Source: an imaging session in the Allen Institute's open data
# A motor cortex neuron that bursts at trial start, almost only after a reward

A mouse spent twenty minutes earning water with the activity of one neuron in its motor cortex. Within four minutes the neuron had begun to answer the start of some trials with a large burst, enough to bring the water in about a second and a half. But the burst came almost only when the previous trial had been rewarded. After a single failure, the same tone drew next to nothing from the cell, and the mouse did no better than its resting activity would roughly predict.

The surrounding cells show how different those two starting points were. Each reward quietened most of them and then roused a small group. Once the next trial began, a second group took over until water came again. The tone therefore met the circuit in one of two states, and the burst, along with a movement, belonged almost entirely to one of them. All of this comes from one session in one animal.

## The circuit and the task

The cells lie 125 µm deep in primary motor cortex, in the upper part of layer 2/3. In general, excitatory cells of this layer combine sensory and thalamic input, excite one another, and drive the deeper neurons that carry commands out of the cortex. In this ten-month-old female they expressed the slow calcium indicator GCaMP6s. Activity is given here as the percentage rise in fluorescence above a cell's quiet level. Fifty-one hand-picked cells were followed at 19 frames per second, for four minutes of rest and later for 97 trials.

One cell, the conditioned neuron, controlled a motorised water spout. The other 50, in a field 0.8 mm across, are called its neighbours here. Each trial began with the spout withdrawing and a tone sounding. Whenever the neuron brightened past a threshold, adjusted once after trial two, the spout stepped closer, with a lag of about a tenth of a second. Covering 6 mm within ten seconds was a hit, and anything less a miss. After a hit, a lick released water and the spout stayed at the mouth until the next trial, which normally waited until the neuron was quiet. The mouse scored 61 hits. Just beforehand, apparently using a different neuron, it had managed one hit in 22 trials for which no traces survive.

Daie and colleagues (2026, bioRxiv preprint) describe this task across 78 sessions in ten mice. They found that performance improves within minutes and that the conditioned neuron gains more activity than the cells around it.

After every trial in this session, the rig also triggered one to three seconds of blue light, logged as photostimulation with no recorded target. It dimmed the signal by about 3%, which has been compensated. On miss trials it caused no other detectable change in any neighbour, but there were no light-free trials for comparison.

## 1. The conditioned neuron bursts after hits and hardly ever after misses

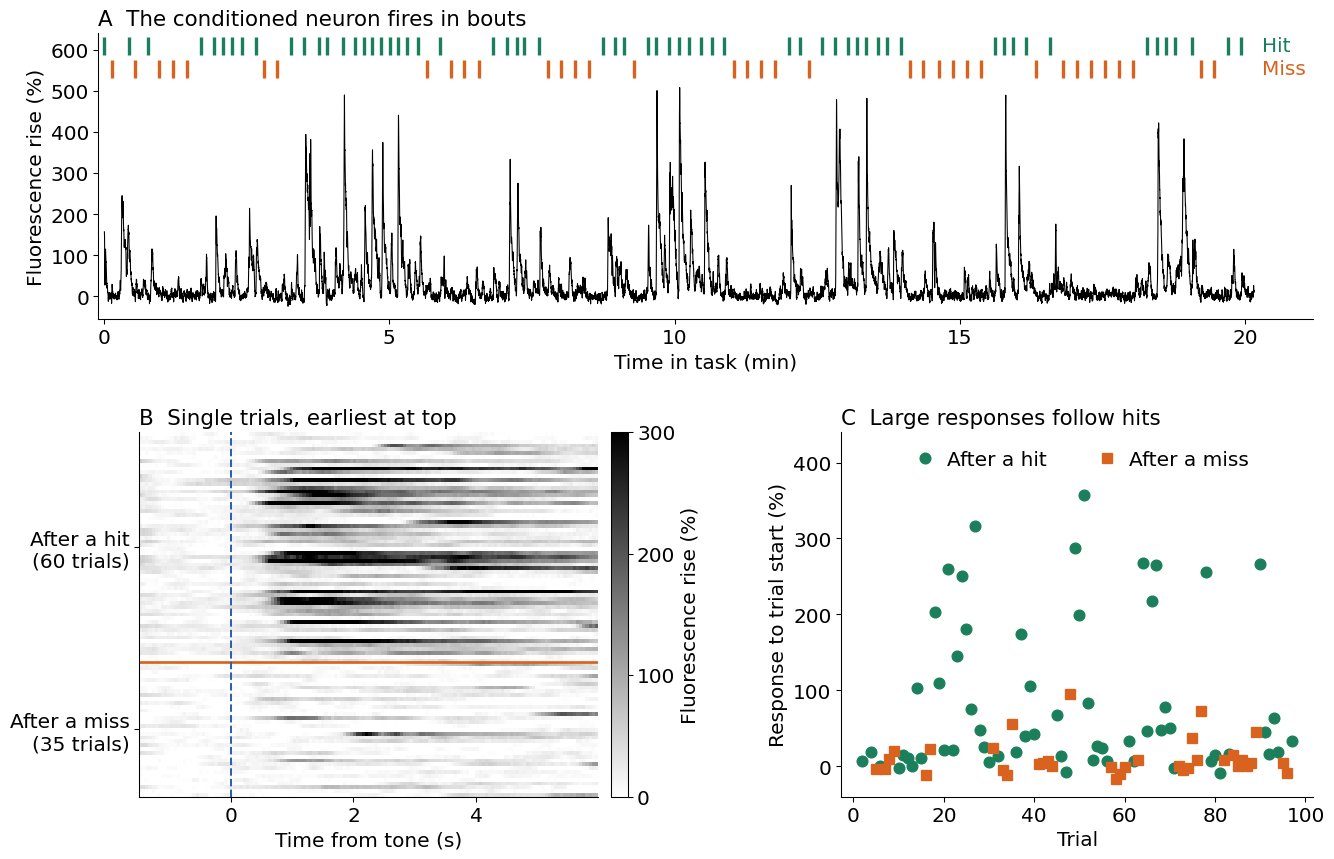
*Figure 1. The conditioned neuron across the session (A), on single trials (B), and as one response per trial (C). B and C omit two early trials won by activity that was already under way.*

On the 60 trials that followed a hit, the neuron brightened by an average of 84 percentage points between 0.3 and 1.8 seconds after the tone. On the 35 that followed a miss, it brightened by 11. It produced a burst, meaning a rise of more than 100 points within two seconds, on 23 trials after a hit and on three after a miss. All 16 bursts above 200 points followed hits.

The dependence reached back just one trial. A hit preceded by a miss restored the response in full, to 106 points, against 79 after two hits. A miss preceded by a hit removed it in full, leaving 10 points, against 11 after two misses. A gradual drift in thirst or image quality would not switch so sharply.

The consequences for the mouse were large. After a hit it succeeded 77% of the time, with a median of 2.1 seconds to bring the spout in. After a miss it succeeded 37% of the time, and those successes took 5.8 seconds. For comparison, the neuron's activity at rest would have delivered the spout in about 34% of ten-second stretches, a rough figure because rest was short.

Outcomes therefore ran in streaks, of up to 13 hits and six misses. They switched between hit and miss 28 times, where a random order gives 45.

The simplest mechanism is a loop that runs through the animal and the apparatus. A burst earns water, and the aftermath of the water makes the next burst more likely. One failure breaks the loop until unprompted activity earns another reward.

## 2. The burst appeared within minutes

At first even a reward was not enough. In the first 17 trials, the response after a hit averaged 18 points. An isolated burst came on trial 14, and from trial 18, three and a half minutes in, bursts were common. From then on the response after a hit averaged 95 points. This was the largest gain of all 51 cells. Over the same period the neighbours' average response went from 8 to 9 points, and the conditioned neuron's response after misses went only from 6 to 12.

The cell also reached levels it had not shown at rest. Its largest resting transient was about 310%, whereas in the task 19 transients passed 300% and the largest reached about 510%. Yet transients above 200% were no more frequent in the task (1.4 per minute) than at rest (1.6), and its quiet fluorescence stayed nearly constant.

The gain bought speed more than reliability. Leaving out the two early trials won by ongoing activity, median time to a hit fell from 4.7 to 2.3 seconds, while the hit rate moved from 53% to 64%, a change within chance. Trials 18 to 37 were the best, with 16 hits and a response after hits of about 110 points. The last twenty slipped to 11 hits and about 60 points. The early period holds only nine trials after hits, and its boundary was chosen by eye, so the size of the gain is approximate.

A fast, selective gain agrees with the published work, although after 22 almost dry trials this mouse may have been re-engaging as well as learning. What this session adds is that the gain was expressed in one context. There is little sign that the cell became generally more excitable. More probably it came to receive stronger input at the start of those particular trials.

## 3. The burst comes with a movement

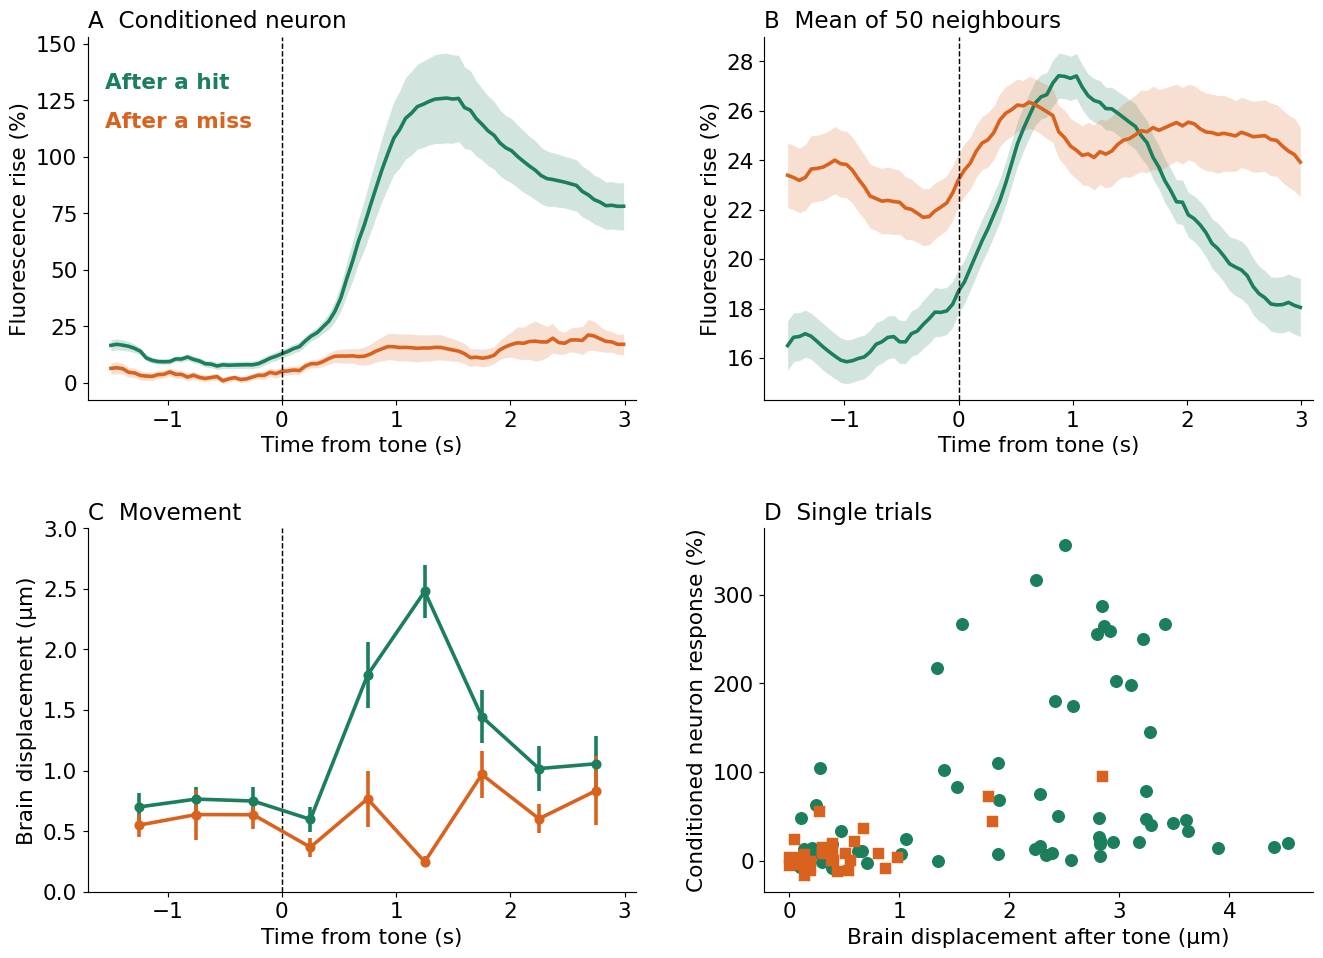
*Figure 2. Trial starts after hits (green) and misses (orange). Bands and bars are standard errors. Note the much smaller vertical range for the neighbours.*

The brain shifts slightly under the microscope when a head-fixed mouse moves, which gives an indirect record of movement about once a second. After a hit, the tone was followed by a sideways shift averaging 2.1 µm. After a miss the figure was 0.5 µm, no more than before the tone. Shifts above 1 µm occurred on 46 of 60 trials after hits and on three of 35 after misses. The mouse was not just reacting to an approaching spout: on trials where the spout had taken at most one step, the contrast was still 1.7 against 0.3 µm.

Of the 26 bursts, 23 fell on the 49 trials with a clear shift, but largely because both followed hits. After hits, the shift was about as large without a burst (2.0 µm) as with one (2.3 µm). That argues against the burst being a motion artefact, as does its slow decay, which left the cell about twice its quiet brightness five seconds after the tone. The movement grew along with the burst, from 1.3 µm in the first 17 trials to 2.3 µm afterwards.

The conditioned neuron responded fairly late. After hits, 27 neighbours brightened at trial start, and they reached half their peak at a median of 0.3 seconds, against 0.7 seconds for the conditioned neuron. Much of that early signal is probably glow from surrounding axons and dendrites. Only 12 neighbours rose beyond the fluctuation common to the whole field, and with it removed their lead shrank to about a quarter of a second.

A likely reading is that the mouse answers the trial start with an action, and that the neuron is sometimes recruited with it. Which body part moved, and whether movement or burst came first, is unknown. The brain made a similar 2 µm shift when the spout arrived on slow hits, so one guess is that the mouse was reaching for the spout.

One result goes against the idea that the cortex simply stops listening after a miss. The neighbours' average still rose then, by 3 points against 8 after a hit, although hardly any single cell did so reliably. Because it started higher, it reached the same level of about 25%. Sharp calcium transients in the first second were equally frequent, about three per cell per minute. The trial start seems to reach the circuit either way, but after a miss it rarely launches the action.

## 4. Drinking quietens most of the circuit

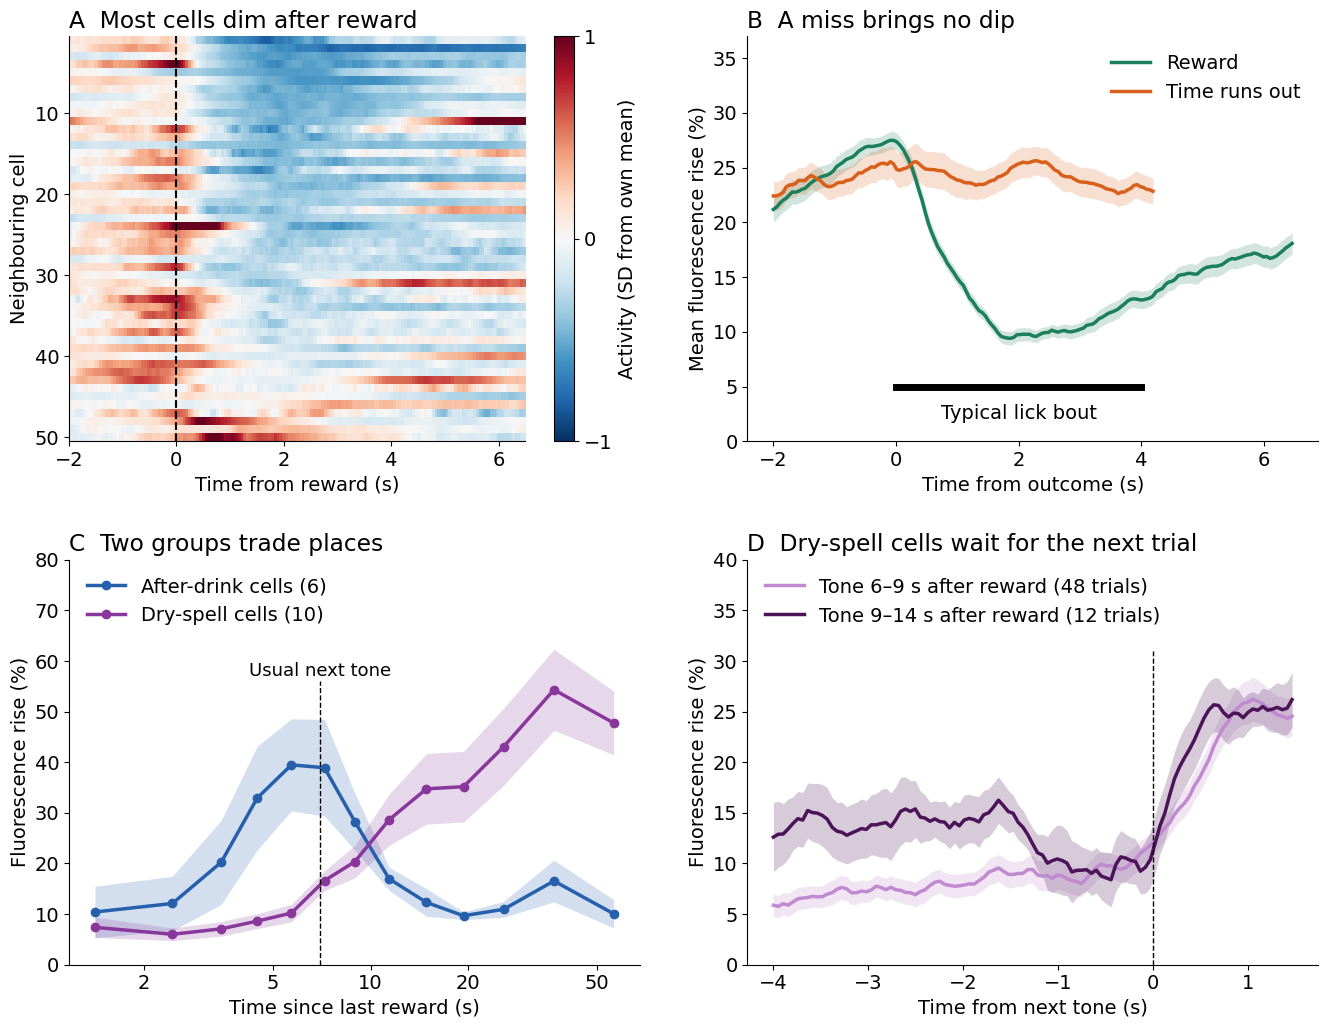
*Figure 3. Neighbours around reward (A), their average after rewards and misses (B), two groups that take turns (C), and the second group around early and late trial starts (D). Bands are standard errors, across cells in C and trials in B and D.*

Each reward set off about four seconds of licking at 7.6 licks per second. Despite this vigorous movement, the circuit was at its quietest. The neighbours' average fell from 27% just before reward to 10% two seconds later. Thirty-three of the 50 dropped reliably below their own session average, and only four sat above it. When a trial ended in a miss, the average stayed at 26%.

Background glow contributes to the dip, but the cells themselves also fell quiet. Their sharp transients dropped from a session average of 2.1 per cell per minute to 0.9 during drinking, and 13 cells dimmed by more than the field as a whole. The dip was complete before the blue light came on, and the brain was comparatively still through most of it.

This was more than the end of an effort, because the same cells averaged 23% at rest. Drinking pushed them well below their idle level, perhaps by withdrawing a steady excitatory drive. Active inhibition is also possible, but inhibitory cells were not recorded.

## 5. Two groups of cells trade places when the next trial begins

The circuit did not recover uniformly. Six "after-drink" cells became active as licking ended, peaked about six seconds after reward and then faded. They averaged 36% between four and ten seconds after reward, and 13% once twenty seconds had passed. Ten "dry-spell" cells did the opposite, climbing from 14% to 45% as their transients tripled in rate. Selecting cells for this contrast inflates it somewhat, but the pattern across all 50 neighbours repeated between the two halves of the session (correlation 0.69).

The groups crossed about ten seconds after reward, but they were not simply keeping time. The dry-spell cells stayed low however late the next trial began, reached 25% within a second of its start, and built further if no water came. On the six occasions when the mouse was still between trials 9 to 11 seconds after reward, the after-drink cells stood at 29% and the dry-spell cells at 12%. With a trial under way at the same delay, the figures were reversed, at 13% and 27%. The change may follow the spout leaving the mouth.

After a hit, the next tone came a median of seven seconds after reward, with the after-drink cells active. After a miss it came at least 19 seconds after the last reward, when the dry-spell cells dominated. The neighbours' activity in the second before the tone revealed the previous outcome on 89% of held-out trials, against 63% for always guessing a hit.

It is tempting to conclude that the after-drink cells prime the burst. Daie and colleagues found that activity before trial start, measured after hits, predicted the conditioned neuron's response, and that learning-related changes in connectivity were concentrated in cells active then. Here, with far fewer cells, activity before the tone did not predict which trials after a hit would carry a burst (a score of 0.54, where 0.5 is chance and 1 is perfect). The after-drink cells mark the favourable state without visibly deciding what happens in it. They could reflect the nearby spout, posture, swallowing or arousal as easily as a memory of reward.

## 6. A few cells divide the trial sharply

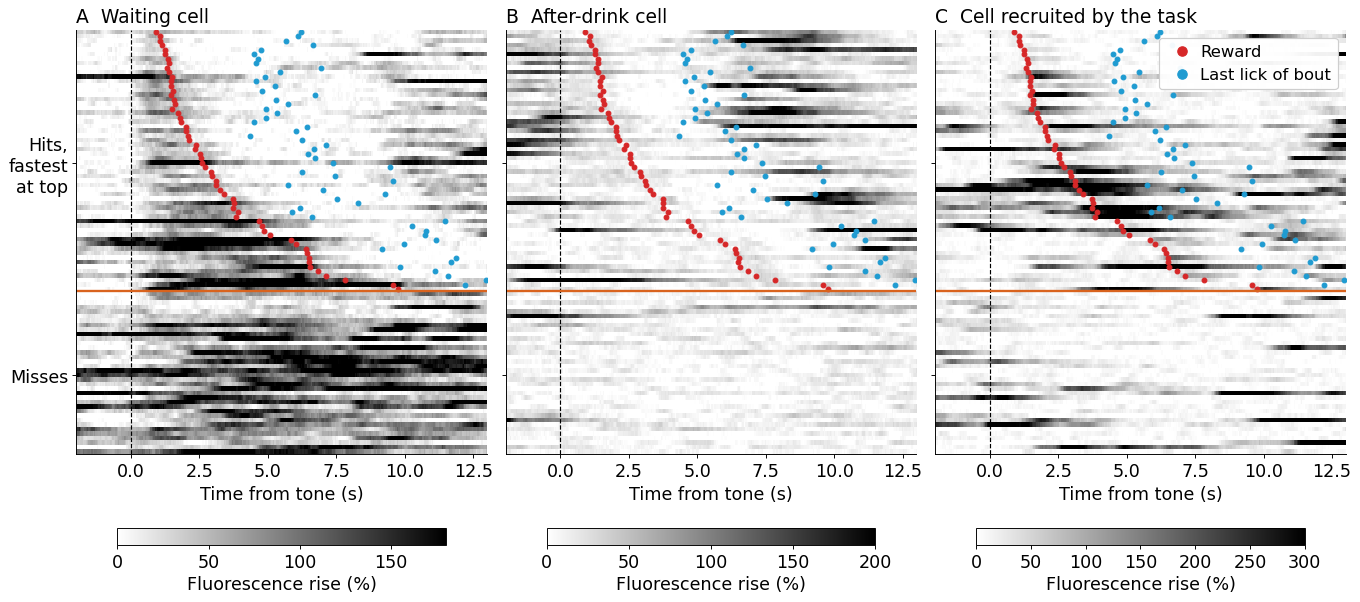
*Figure 4. Three unusual neighbours. Each row is a trial, with hits above the orange line and misses below it.*

The clearest dry-spell cell behaved like a switch for waiting. It came on at the tone and stayed on until water arrived, however long that took. Three to four seconds into a trial it stood at 124% on slow hits, when the spout was still on its way, and at 5% on fast hits, when the mouse was already drinking. It fell after all 58 rewards examined. The end of a missed trial did not turn it off, and it was still at 64% just before the next tone. Yet it stayed dark through long pauses after hits. It may signal that the spout is out of reach, or a posture held until the spout returns.

One after-drink cell was its complement. It rose from 7% during licking to 59% about two seconds after the last lick, and stayed nearly silent through misses.

A third cell was almost silent at rest, with two transients in four minutes, and then produced 86 in the twenty minutes of the task. Its average peaked 0.3 seconds after reward, just as most other cells were shutting down. It responded on 26 of 58 rewards and often fired at other times too. Input related to the nearby spout or to the onset of licking could explain why rest barely engaged it.

## 7. Roles were stable in the task but only faintly visible at rest

Apart from the conditioned neuron's gain, the circuit changed little. A cell's average time course around tone and reward correlated at a median of 0.87 between the first and second halves of the session, as high as between alternate trials (0.84). With the common rise and dip removed, the figure was 0.5 to 0.75, depending on how strictly, against about zero for mismatched cells. Many cells had their own role and kept it.

Rest was the busier condition. Neighbours produced 3.1 transients per minute at rest and 2.1 in the task, and 37 of the 50 slowed down. Cells that were active at rest tended to be active in the task (rank correlation 0.54), but their partnerships carried over poorly. Pairs were only weakly correlated in either condition, averaging 0.03 to 0.04. The pattern of which pairs fluctuated together at rest matched the task pattern at 0.23. That is above chance, but about half the 0.46 to 0.58 reached by equally short pieces of the task itself. Cells with similar task roles were barely more coupled at rest than other pairs.

The task's groupings therefore probably owe more to inputs that arrive with moving, waiting and drinking than to tight local assemblies that also fire together spontaneously. Four minutes of rest is a small sample, however, and its two halves matched each other at only 0.15.

## What remains open

The session shows that the burst, and the movement that goes with it, depended on the previous trial. It cannot say which part of a hit mattered. Water may have renewed the animal's engagement. Mice are known to move between engaged and disengaged states lasting minutes, which track arousal and movement (Hulsey and colleagues, 2024, Cell Reports), and a hit could be a sign of such a state as well as its cause.

Alternatively, the effective cue may never have been the tone. Only after a hit does the spout withdraw from right at the mouth, and the mouse may have learned to respond to that. The nine trials on which the spout withdrew from more than halfway in after a miss produced no bursts, so a moving spout alone was probably not enough. Giving free water after some misses, and bringing in a dry spout after others, would separate these explanations.

